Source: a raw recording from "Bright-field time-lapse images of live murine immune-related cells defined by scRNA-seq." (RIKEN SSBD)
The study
Single live mouse cells were filmed, then isolated by an automated cell picker and profiled by single-cell RNA sequencing, which gave each cell its type. One set covers three cell lines (T cell, leukemia, hematopoietic progenitor), the other primary blood CD4+ T, CD8+ T and B cells.

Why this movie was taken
It is one of many in a collection pairing label-free movies with sequencing-defined cell types, and was not chosen for any event. This cell was typed as the hematopoietic progenitor line; the file name suggests the three lines were imaged as a mixture. Greyscale bright field, Nikon Ti2-E, 20x objective, one focal plane, 30 frames, 1 min apart, 0 to 29 min. Brightness is optical contrast and depends on focus; there is no reporter. The field is a 32 x 32 µm crop, enlarged 4x to 0.08 µm per pixel, with fixed contrast and no frames dropped or averaged. The crop appears to be re-centred on the cell (inferred), so travel cannot be read and neighbours or debris may shift. Any other cell in view is of unknown type. No treatment or control is recorded; medium, temperature and substrate are unknown.

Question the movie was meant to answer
What do the shape, outline and internal texture of this cell look like over 29 minutes, and do they change?

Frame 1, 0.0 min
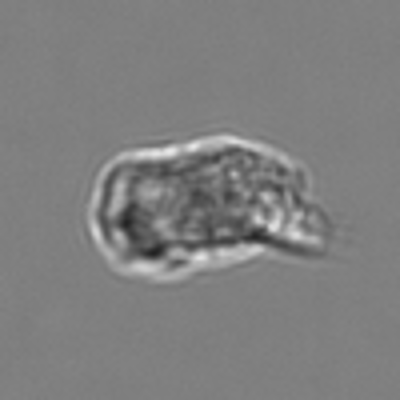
This is a single living hematopoietic progenitor-line cell, a blood precursor whose soft body is shaped by a thin actin-myosin cortex beneath its membrane. In migrating human CD34+ progenitors, actin marks the leading edge while CD43, CD44 and moesin fill the rear tail, or uropod (PMC2794375); in migrating dendritic cells, lysosomes gather in that tail (PMC8184920). The movie applies no recorded stimulus. It asks how much this cell's outline and interior change by themselves over 29 minutes, as a label-free counterpart to its transcriptome.

The cell starts out strongly polarised rather than round, about 19 µm long and 10 µm wide. One end is broad and smooth-edged. The other narrows to a lumpy tip trailing faint, thin extensions, probably retraction fibres. Granules and bright, vesicle-like bodies crowd toward that narrow end, whereas the broad half is more even and may hold the nucleus, although no nuclear boundary is clear without a label. This layout suggests an adherent, amoeboid cell with its front at the broad end and a uropod behind. A single frame cannot prove that; the test will be whether the two ends keep their identities and remodel differently.

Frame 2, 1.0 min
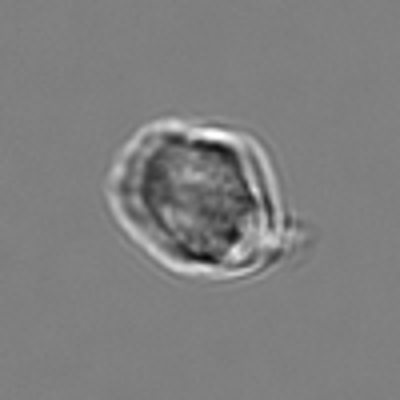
The cell pulls itself together within one minute, shortening from about 19 to 15 µm and widening from about 10 to 12 µm, so the elongated body becomes a short oval. Most of the narrow, granular half is drawn into the body, leaving a small lumpy knob with faint extensions. Myosin contraction of the cortex as rear adhesions give way would explain such fast shortening. Against the static background, the knob lies about 5 µm from where the old tip was, so that tip was not held fast. The footprint shrinks by about 14%, so the cell has probably become thicker, which would help explain the stronger edge contrast.

The broad end does not advance. Instead the whole body shifts about 4 µm sideways, across its long axis, so this is not simply a rear catching up behind a moving front; a pivot during partial detachment is possible. Bright vesicle-like material still sits beside the knob, so the cell keeps some of its axis despite rounding. A paler rim now separates the granular interior from the outline at the broad end and above the knob. This could be organelle-poor cortex or a thin lamella, though focus fringes can mimic it.

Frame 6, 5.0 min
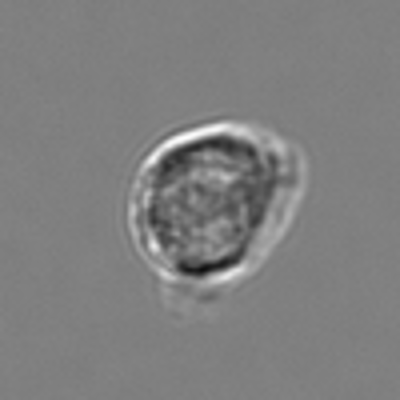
The cell takes apart its first polarity and builds a new one within about three minutes, while staying where it is. The rear knob is gone by 2 min, leaving a smooth oval. By 3 min the long axis has swung by about 65°, and a notch sets off a dark lobe at one end, probably through local cortical contraction. At 4 min a vesicle-rich tip with thin trailing fibres appears on a different flank, facing a widening pale rim. By 5 min that tip has been withdrawn, and the rim has become a granule-free flap about 3 µm wide, most likely a thin, actin-driven lamella.

A flap opposite a recent tail is the layout of a crawling cell, but the cell's centre moves less than 1 µm in each of these minutes relative to the static background, so polarity is being rearranged without travel, perhaps because the flap gains no grip. The body could also have turned in place, since frames a minute apart cannot track its surface. The faint veil about 5 µm from the old tail may be leftover tail membrane or a new protrusion. The earlier idea of a lasting uropod axis no longer holds.

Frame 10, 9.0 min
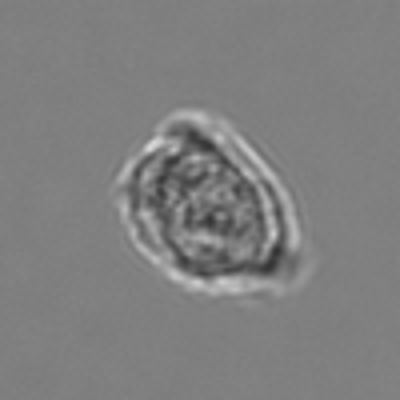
The cell reshapes its margin almost on the spot until 8 min, then breaks away. At 6 min the body bends into a bean shape as the flank beneath the flap caves in, and the cell edges about 2 µm away from the flap side, so that flap is not leading. Granular cytoplasm bulges toward the flap's far end; this lobe is most distinct at 7 min, then broadens back into the body by 8 min as the hollow fills. Local cortical contraction pushing cytoplasm into a weaker region would explain this, but uneven adhesion could also bend the cell. Between 6 and 8 min the cell's centre moves less than 0.5 µm per minute.

By 9 min the cell is angular, about 16 by 12 µm, with corners at three places, and its centre has jumped about 6.5 µm in one minute relative to the static background. It moved toward the side whose corner now carries a faint, soft-edged veil, as expected if a thin protrusion there has gained traction. The footprint also grows by about 9%, so the cell has probably spread a little; the softer edge contrast fits, though a focus shift could contribute.

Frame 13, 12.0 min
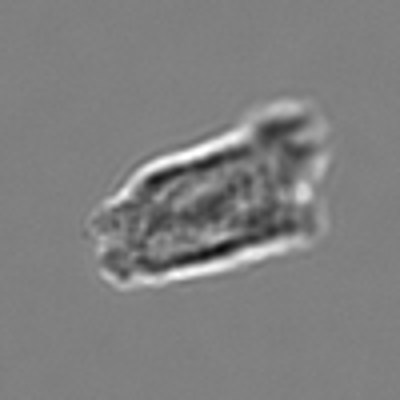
The cell now travels quickly with a clear front and rear, covering about 9 µm per minute for three minutes relative to the static background. At 10 min the smooth, pale rim leads and granular cytoplasm trails in a ragged end behind it. A minute later the cell has stretched from about 15 to 20 µm: a granule-poor protrusion extends from one corner of the rimmed side, in the general direction of travel, while a notch sets off the granular end as a lobe. Actin-driven protrusion at the front, with cortical contraction along the flanks and rear, probably produces this shape.

By 12 min the flanks are straight and strongly contrasted, the notch has smoothed out and the cell is about 21 µm long but only about 10 µm wide, as expected of a body under lengthwise tension. The clear end carries blurred folds, perhaps ruffles lifted above the focal plane, while the granular end splits into small knobs. The two ends keep their characters and their places relative to travel for three frames, so the clear end is the front and the granular end is most likely a uropod, although the path itself swings through a wide turn.

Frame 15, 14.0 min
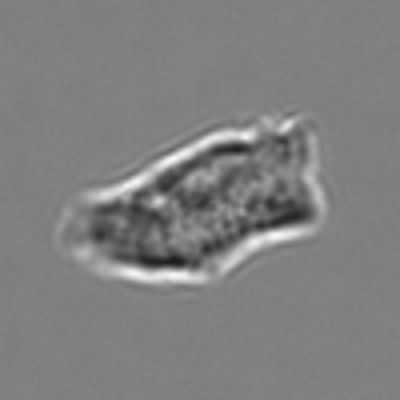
The cell keeps its granular end at the rear while it changes heading. By 13 min it has moved another 7 µm toward its clear, broad, folded margin. The granular end follows faster than the front advances, so the cell shortens from about 21 to 19 µm. The small knobs there merge into a rounded lobe about 5 µm long, packed with fine granules and joined to the body by a neck. Its weak edge contrast suggests that the lobe is thin. A contracting uropod fits this well.

By 14 min the cell has turned sharply and swept about 5 to 6 µm largely sideways, with its long axis barely rotated. The neck has gone, and the lobe has become a broad taper with a granule-free cap about 2 to 3 µm wide. This end has still moved slightly forward, toward the body, so the cap is more likely loose tail membrane or an idle ruffle than a driving lamella. The clear end loses its pale zone, granules come close to its margin and small knobs appear at one corner, yet this edge advances about 3 µm and stretches the cell back to about 21 µm. Cytoplasm has probably flowed into the former front as the cell turned.

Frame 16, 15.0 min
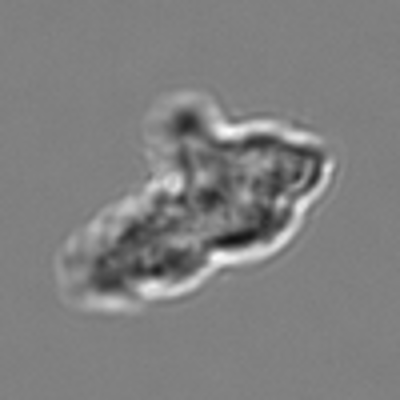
The cell slows to about 2.6 µm per minute and sends out a side protrusion while its pointed end keeps advancing. The end opposite the granular taper has lost its knobs and narrowed to a compact, sharp-edged corner with granules close to the margin. It moves forward about 3 to 4 µm relative to the static background, whereas the granular end follows by only 1 to 2 µm, so the cell lengthens to about 23 µm. A sharp, granule-filled tip is therefore the leading point here, without any obvious lamella.

On the flank, which was straight and sharply outlined a minute ago, a rounded lobe about 6 µm wide has appeared. Its faint rim and blurred dark core suggest that it is thin or lifted out of focus. It could be a bleb, pushed out by pressure where the cortex weakened, or an actin-driven pseudopod; one frame cannot separate them. At the trailing end, the pale cap persists and spreads along the adjacent flank as a thin, folded veil, probably slack membrane of a rear that is not keeping up. A round vesicle about 1.5 µm across lies in the cleft between lobe and taper, possibly the bright body near that flank at 14 min.

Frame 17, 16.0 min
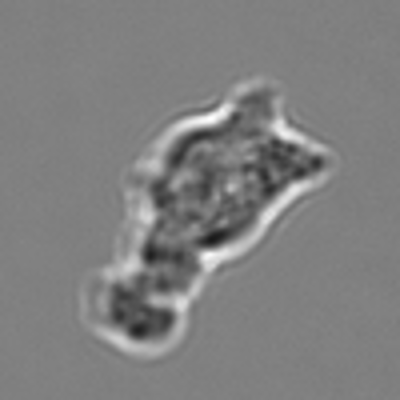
The cell moves on about 5 µm, with its pointed corner leading and its granular end pulled along behind. That corner narrows into a granule-filled point while advancing about 4 µm, so it is neither a contracting nor an anchored rear. The blurred side lobe seen at 15 min has gone, leaving a smooth, sharply outlined flank. Loss within about a minute suits a bleb pulled back by a re-formed cortex, although a pseudopod can collapse as fast. A smaller blunt protrusion, about 4 µm wide, now rises nearer the leading corner; it could be new or the same lobe shifted along the flank, so the cell still probes in two directions.

The granular end, which also moves forward by about 4 µm, draws in its pale cap: dark granules fill much of it, forming a rounded lobe joined to the body by a neck about 5 µm wide. The neck lies near a notch already present at 15 min, so local cortical contraction probably deepened it, gathering the tail into a uropod-like knob. A thin veil still spans the adjacent flank.

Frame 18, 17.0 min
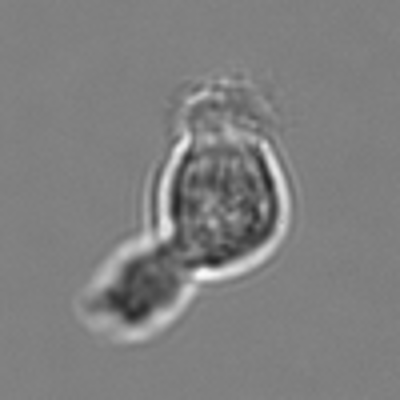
The cell pauses, moving only about 2 µm, and switches its protrusion from the pointed corner to one thin, ruffled veil. The blunt protrusion seen at 16 min has probably spread, in the same place relative to the static background, into a granule-free, folded veil about 8 µm wide, most likely an actin-driven lamella, which argues against it being just a bleb. Meanwhile the leading point and the veil along the trailing flank have been withdrawn, leaving a barrel-shaped body with smooth, strongly contrasted sides, as expected if cortical tension rises away from the veil.

The granular lobe persists, roughly opposite the veil, as a sausage about 9 µm long joined through a neck of about 4 µm, and is drawn about 2 µm toward the body. Its soft outline suggests that it is out of focus, perhaps lifted off the substrate, as uropods often are in other leukocytes. Having stayed on the trailing side since 10 min, it is best read as a uropod. Whether the body follows the new veil will show if this is a true front.

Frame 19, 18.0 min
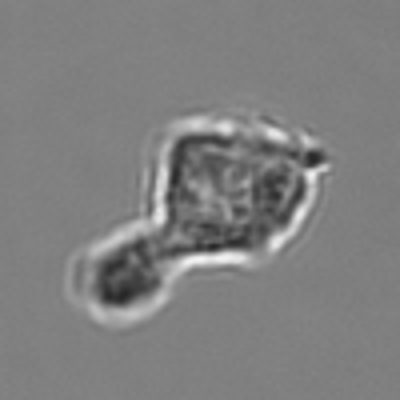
The cell abandons the veil it had at 17 min and resumes travel along its other flank, moving about 4 µm. The body does not follow the veil; the broad granule-free sheet collapses to a folded rim about 1 to 2 µm wide, so that protrusion was short-lived too. At the rim's end, on the advancing side, a corner carries a dark knob about 1.5 µm across with short spikes. It lies about 6 µm beyond where the cell reached a minute ago, so it is newly extended and not a point left stuck to the substrate; gathered membrane and actin in a small ruffle would fit. The body has broadened into an angular shape about 12 by 10 µm, with granules near the knob, perhaps because cytoplasm flowed that way.

The granular lobe stays attached by a neck of about 3 to 4 µm and is towed forward by about 3 µm. It becomes shorter, about 7 µm, rounder and sharper, perhaps as it settled nearer the focal plane or was partly drawn in. Both changes fit a uropod. A faint crescent at its tip could be slack membrane or a focus fringe.

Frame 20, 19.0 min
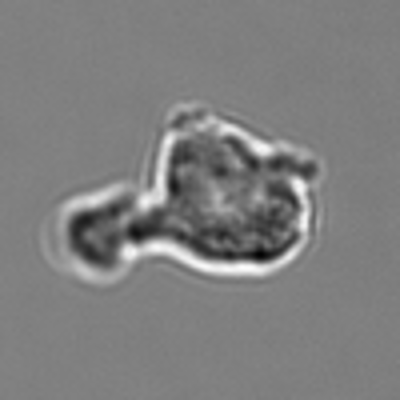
The cell speeds up to about 7 µm per minute and tightens the base of the granular lobe it tows. The lobe keeps about the same size, but its neck is now a distinct waist about 3 µm wide, packed with dark granular material and pinched on both sides, probably by local actin-myosin contraction. Whether cytoplasm moves through the waist cannot be read. The lobe has also swung by nearly 30°, toward the line of travel, as a loosely attached or lifted tail would when the body turns ahead of it.

On the body, the folded rim has drawn in to a smooth, taut edge between two small dark knobs, so nothing remains of the 17 min veil. One is the earlier knob, now about 4 µm long; it has moved forward by several micrometres with the cell, so it is carried at the front margin and not anchored. The other is new, at the opposite corner of the edge, and may be a ruffle or a retracting point. The crescent at the lobe tip could still be a focus fringe, since similar lines parallel the body flank. No broad lamella is visible, so this fast step is probably driven by protrusion outside the focal plane or too brief to catch.

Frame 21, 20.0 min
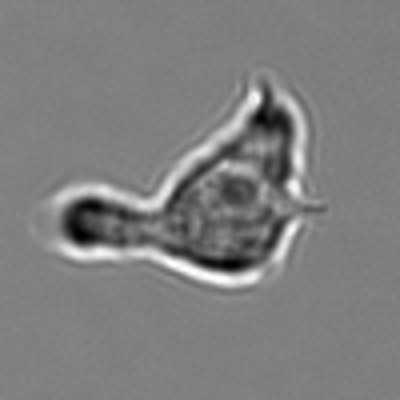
The cell advances another 7 µm and draws its body into a taut triangle while its tail relaxes. The lobe, still trailing, is now a nearly parallel-sided arm about 4 µm wide, with fine granular cytoplasm continuous into the body, so the waist at 19 min was brief. Its sharper sides suggest that it has settled nearer the focal plane. A faint cap remains beyond its tip, where the strong edge contrast is lost; since the arm is being towed, this is more likely thin tail membrane than a lamella.

Away from the arm, the elongated knob has become a dark, pointed corner that lags beside the body: it shifts only about 3 to 4 µm relative to the static background while the body moves 7 µm. This fits a lingering adhesion that holds one corner back and pulls the flanks straight. A thin fibre reaching about 2 µm beyond the leading side lies where the cell had not been a minute ago, so it is probably a new, filopodium-like spike. A round, dark inclusion about 3 µm across has come into view, perhaps a nucleolus or a large vacuole.

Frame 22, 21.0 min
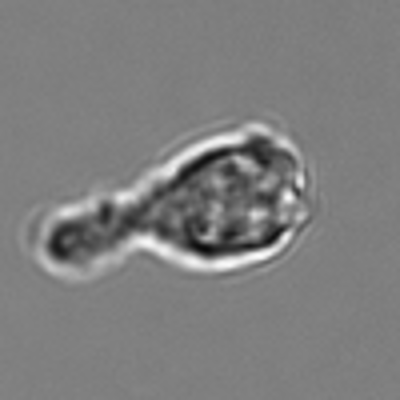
The cell draws in its stretched corner and becomes a smooth pear, still moving with the blunt end ahead. The dark corner pulls back by about 4 to 5 µm relative to the body, leaving a small dark bump, and the thin fibre is gone. Cortical contraction probably rounded the body as an adhesion at that corner gave way, although no adhesion is visible without a label. The cell's centre shifts about 5 µm, mostly away from that corner, and the blunt end edges forward by 3 to 4 µm. Small bright vesicle-like bodies and folds now gather there, so vesicles are not confined to the rear in this cell.

The arm trails behind and narrows at its base to about 3 µm. Its softer outline suggests it has lifted again, and a small dark knob on its flank may be a fold or granule. A complete edge now surrounds the tip, so the earlier cap has been drawn in, as in a retracting tail. The round inclusion is no longer recognisable amid coarser texture; rotation or a focus change could hide it, so its identity remains unknown.

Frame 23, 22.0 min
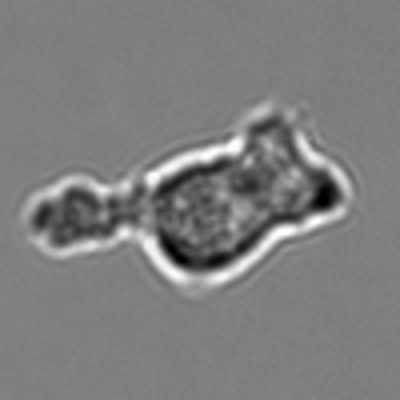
The cell surges forward about 9 µm in one minute, protruding from its leading blunt end. That end has divided into two prongs: a short, square-tipped one about 3 to 4 µm wide containing bright vesicle-like bodies, and a tapered one ending in a very dark tip. The front edge advances about 10 to 11 µm and the tail about 7 to 8 µm, so the cell lengthens by 2 to 3 µm, to about 26 µm. Actin-driven protrusion probably made the prongs, and the smooth concave edge between them suggests cortical tension strung between two extended points. Faint material beyond the square tip may be ruffles or a thin lamella.

The granular arm is towed along behind and turns knobbly, with a narrow neck about 3 µm wide. A nodular, necked appendage that trails a protruding front is what a uropod should look like, and its lumps may be organelles packed into a contracted tail. The finely textured, rounded bulge beside the neck may hold the nucleus, which in other migrating leukocytes often lies just ahead of the uropod, but no boundary is visible.

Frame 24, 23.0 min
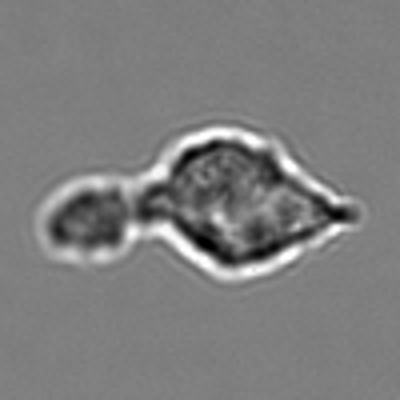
The cell settles a split front into a single point. It withdraws the short, square-tipped prong, and the other prong narrows from a blunt dark tip to a spike about 1 to 2 µm wide, with straight flanks converging on it. The spike is not an anchored, retracting point: relative to the static background, its tip lies about 8 µm beyond the prong tip of a minute ago, while the cell's centre moves 6 to 7 µm. It therefore leads the cell, perhaps as a bundled actin protrusion or a folded thin front, and cortical tension probably straightens the flanks behind it. Overall length stays near 26 µm, because front and tail advance by similar amounts.

At the trailing end, the knobbly arm has rounded into a smooth lobe about 6 by 4.5 µm, beyond a neck of about 3 µm. Cortical tension may be gathering its cytoplasm into a bead, and its softer edge suggests that it has lifted again. A pale band crosses the junction between lobe and neck, but a focus fringe could produce it, so it does not show separation. The body also bulges on one flank, perhaps because it rolled or its contents shifted.

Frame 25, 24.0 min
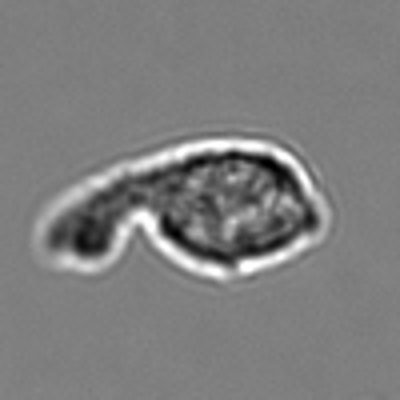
The cell flows forward into its spike while its rear catches up. The centre moves about 7 µm almost exactly along the long axis; the front edge advances about 5 µm and the tail about 7 µm, so the cell shortens from about 26 to 24 µm. The spike is reduced to a small dark corner on a smooth oval body about 12 by 9 µm, but that corner lies ahead of the old spike tip, so the body has overtaken the spike and it has not recoiled. Contraction at the rear, pressing cytoplasm toward the front, would explain this.

The granular arm remains behind. Its bead has opened into a bent arm whose granular cytoplasm runs continuously into the body, so the pale band at 23 min was not a separation, and some of its contents may have moved forward. One flank is now a smooth arc from arm to body, while the other keeps a sharp cleft, perhaps from one-sided contraction or a pivot of the arm. A dark clump about 2 µm across near the tip could be packed organelles or a fold. The arm is carried along by a steadily moving cell and shows no lamella, so it is best read as a uropod.

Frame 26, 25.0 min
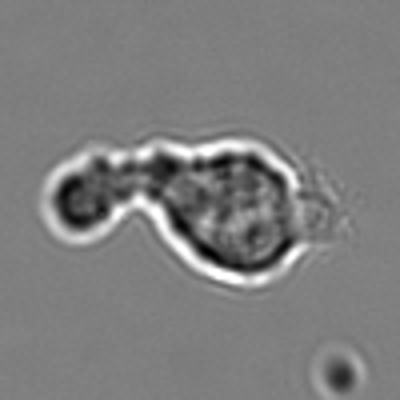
The cell builds a new thin front at its leading end. In one minute the dark corner there gives way to a granule-free, folded veil about 4 to 5 µm long and 5 to 6 µm wide. The strong edge contrast is lost where the veil joins the body, as expected of a very thin sheet. The veil lies beyond anything the cell occupied a minute ago, so actin-driven ruffling is far likelier than leftover membrane. The cell's centre moves about 5 µm, much of it sideways, so the cell is turning as it forms this sheet.

At the trailing end, the smooth arm turns knobbly again: its tip rounds into a bead about 5 µm across, behind a lumpy neck of about 3 to 4 µm. Local cortical contraction could gather cytoplasm this way. A thin veil opposite a beaded, granular tail was also seen at 17 min, but then the body did not follow the veil and it collapsed within a minute. Whether cytoplasm now moves into this one will show if it is a working front or another trial.

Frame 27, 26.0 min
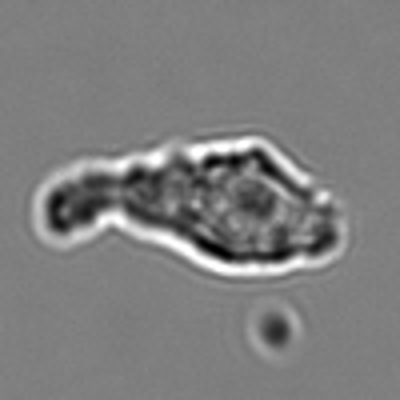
The cell moves into its new front. The centre advances about 6.5 µm, and the region ahead that held the thin veil at 25 min is now taken up by a blunt, granular protrusion about 3 to 4 µm long, with a distinct edge and a small notch at its base. Cortical contraction probably drove cytoplasm in behind the actin-rich sheet as the main body narrowed to about 8 to 9 µm. Unlike the veil at 17 min, this one served as a working front.

At the trailing end, the bead has opened into a bent arm, and granular cytoplasm now broadens part of the former neck into a taper, as if the tail were being drawn into the body. A nearby particle shifts by about 6 µm toward the cell's rear and flank, by the same amount and in the same direction as the background texture, so the particle is stationary and the cell really is travelling, with the arm behind. Motion of the medium is therefore an unlikely cause here, unless the particle is stuck down. A dark, rounded inclusion about 3 µm across is visible again, perhaps the one seen at 20 min.

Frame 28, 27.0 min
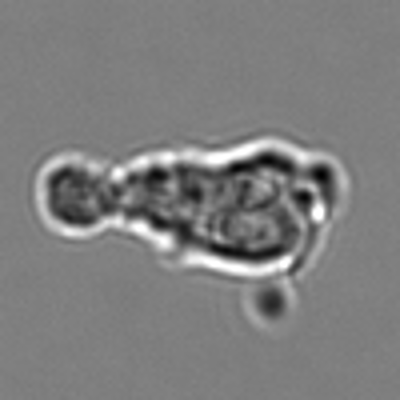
The cell's front stalls. Its leading edge reaches almost the same line as a minute ago, within about 0.3 µm, and the centre moves under 3 µm, nearly all of it sideways. The blunt granular protrusion is replaced by a crescent-shaped, granule-free veil about 9 µm long and 2 to 3 µm wide, wrapped around a now rounded body margin. Since the edge has not advanced, granular cytoplasm has probably been pulled back from the front, leaving a thin sheet that may still ruffle by actin assembly; the dark knobs at one corner may be its folds.

The trailing arm beads again, with a tip about 5 µm across behind a neck of about 3 µm, and also stays nearly in place. It has alternated between bead and open arm since 23 min, perhaps through pulses of contraction, but one-minute sampling cannot give their rhythm. The particle's 2 µm approach to the flank is the cell's own sideways shift, because the particle has not moved against the background. Two rounded compartments, each 3 to 4 µm, appear in the body; they could be nuclear lobes or vacuoles.

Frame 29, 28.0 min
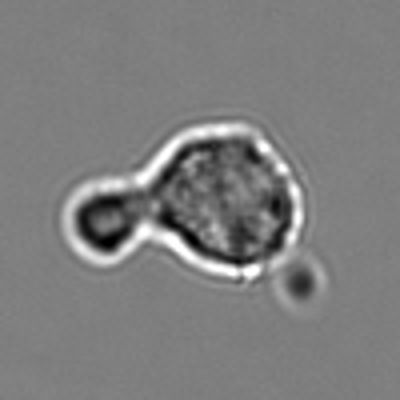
The cell collapses its front and contracts into a round body with one bead attached. The crescent-shaped veil is gone, leaving only small bright and dark spots along a smooth margin, probably the last folds of withdrawn membrane. The leading edge pulls back by about 4 µm relative to the static background while the bead hardly moves, so the whole cell shortens from about 25 to 19 µm from the front, and the body rounds to about 12 µm across. Myosin contraction throughout the cortex, with weakened adhesion at the front, would explain this; the bead may be the better-anchored end for the moment.

The granular taper behind the bead has mostly been drawn into the body, while the bead itself stays about 5 µm across on a short neck of about 3 µm. Its smooth outline and clear centre suggest that it has rounded up, though a focus shift could contribute. The stationary particle now lies just beyond the former front corner because the margin has retreated to it. This is the first clear backward step since the cell began to travel. The two compartments are no longer distinct, so they remain unidentified.

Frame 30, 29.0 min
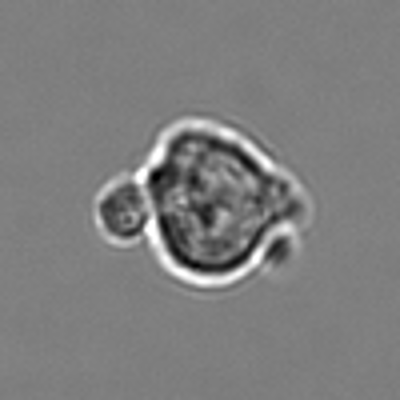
The cell draws its bead up against the body and starts protruding again at the former front. The bead moves about 4 µm toward the body, which itself shifts about 3 µm, so this minute is mainly a retraction of the tail. The short neck has disappeared, and the bead, now about 4 µm across, sits directly on the body. Cortical contraction at the base, or retraction of the neck, could do this. A pale line crosses the junction, but a focus fringe or overlap could produce it, and a similar band at 23 min proved not to be separation. The bead shows granules and a ring-like vesicle about 1 µm across, so its clear centre at 28 min was probably a focus effect.

Opposite, a low-contrast, folded protrusion about 3 µm long has formed, probably actin-driven ruffling. The dark spot beneath it is the stationary particle, now against the flank. Renewed protrusion opposite a retracting bead fits a uropod. Since 8 min the cell has ended up about 90 µm from its starting place, along a winding path of about 120 µm, and the granular, bead-bearing end has stayed at the rear while every front was replaced within minutes.

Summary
A blood precursor of this kind probably moves and shapes itself through actin assembly that extends thin margins, myosin tension in the cortex, and adhesions that anchor and release. The crop follows the cell, but faint static background texture lets its travel be read. The cell began polarised and about 19 µm long, rounded within a minute, lost its first granular tail by 2 min and formed another briefly at 4 min, all with little travel. At 8 to 9 min it broke away, and by 29 min it was about 90 µm from there, at roughly 2 to 9 µm per minute. From 10 min a granular end trailed; it became a necked lobe at 13 min and again from 16 min, then an arm or bead. Opposite it or on the flanks, lobes, veils, prongs and a spike formed and vanished within one to three minutes, while the cell stretched to about 26 µm. The front stalled at 27 min and retracted at 28 min, and the bead was drawn in by 29 min. The trailing lobe is most likely a uropod.

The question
The movie answers the question well for the outline: it changes strongly, from elongated (0 min) to compact (2 to 8 min), stretched (12 min), waisted (19 min), arm-bearing (24 min) and rounded with a bead (29 min), many changes taking only a minute. Elongation and tail accompany travel; the compact phase does not. Texture is answered less well. The interior is granular throughout, and granules and vesicle-like bodies shift between the body, lobe and tips, but rotation and focus could mimic some of this. Neither a nucleus nor the 3 to 4 µm inclusions (20, 26 and 27 min) can be identified. One cell cannot show what is typical: another cell of this line in the collection stays nearly round for 29 min.

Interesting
1. The granular lobe trails while every front is replaced (10 to 29 min). Human CD34+ progenitors form uropods rich in CD44 (PMC2794375), and this one behaves like one. Its rear position is nearly certain; its molecular identity is not. Live CD44 labelling and a myosin reporter would test it. Passive drift is unlikely, since the lobe keeps to the rear through turns and a nearby particle stays still, but it is not excluded.

2. The same lobe alternates between bead and open arm (23 to 28 min), ending as a bead against the body. This could be pulsed contraction at the neck, or tension beading a thin tail. The shape changes are clear, but a rhythm is not. Imaging every few seconds in several focal planes, with and without ROCK or myosin inhibition, would separate these. A membrane dye and photobleaching would show whether the bead stays connected.

3. Not every front works. The body ignored the veil of 17 min but moved into that of 25 min, and the front stalled at 27 min. This could reflect self-exciting actin assembly combined with uneven grip; I am moderately sure the veils are actin-driven. An F-actin reporter, Arp2/3 inhibition and substrates of different adhesiveness would test this.

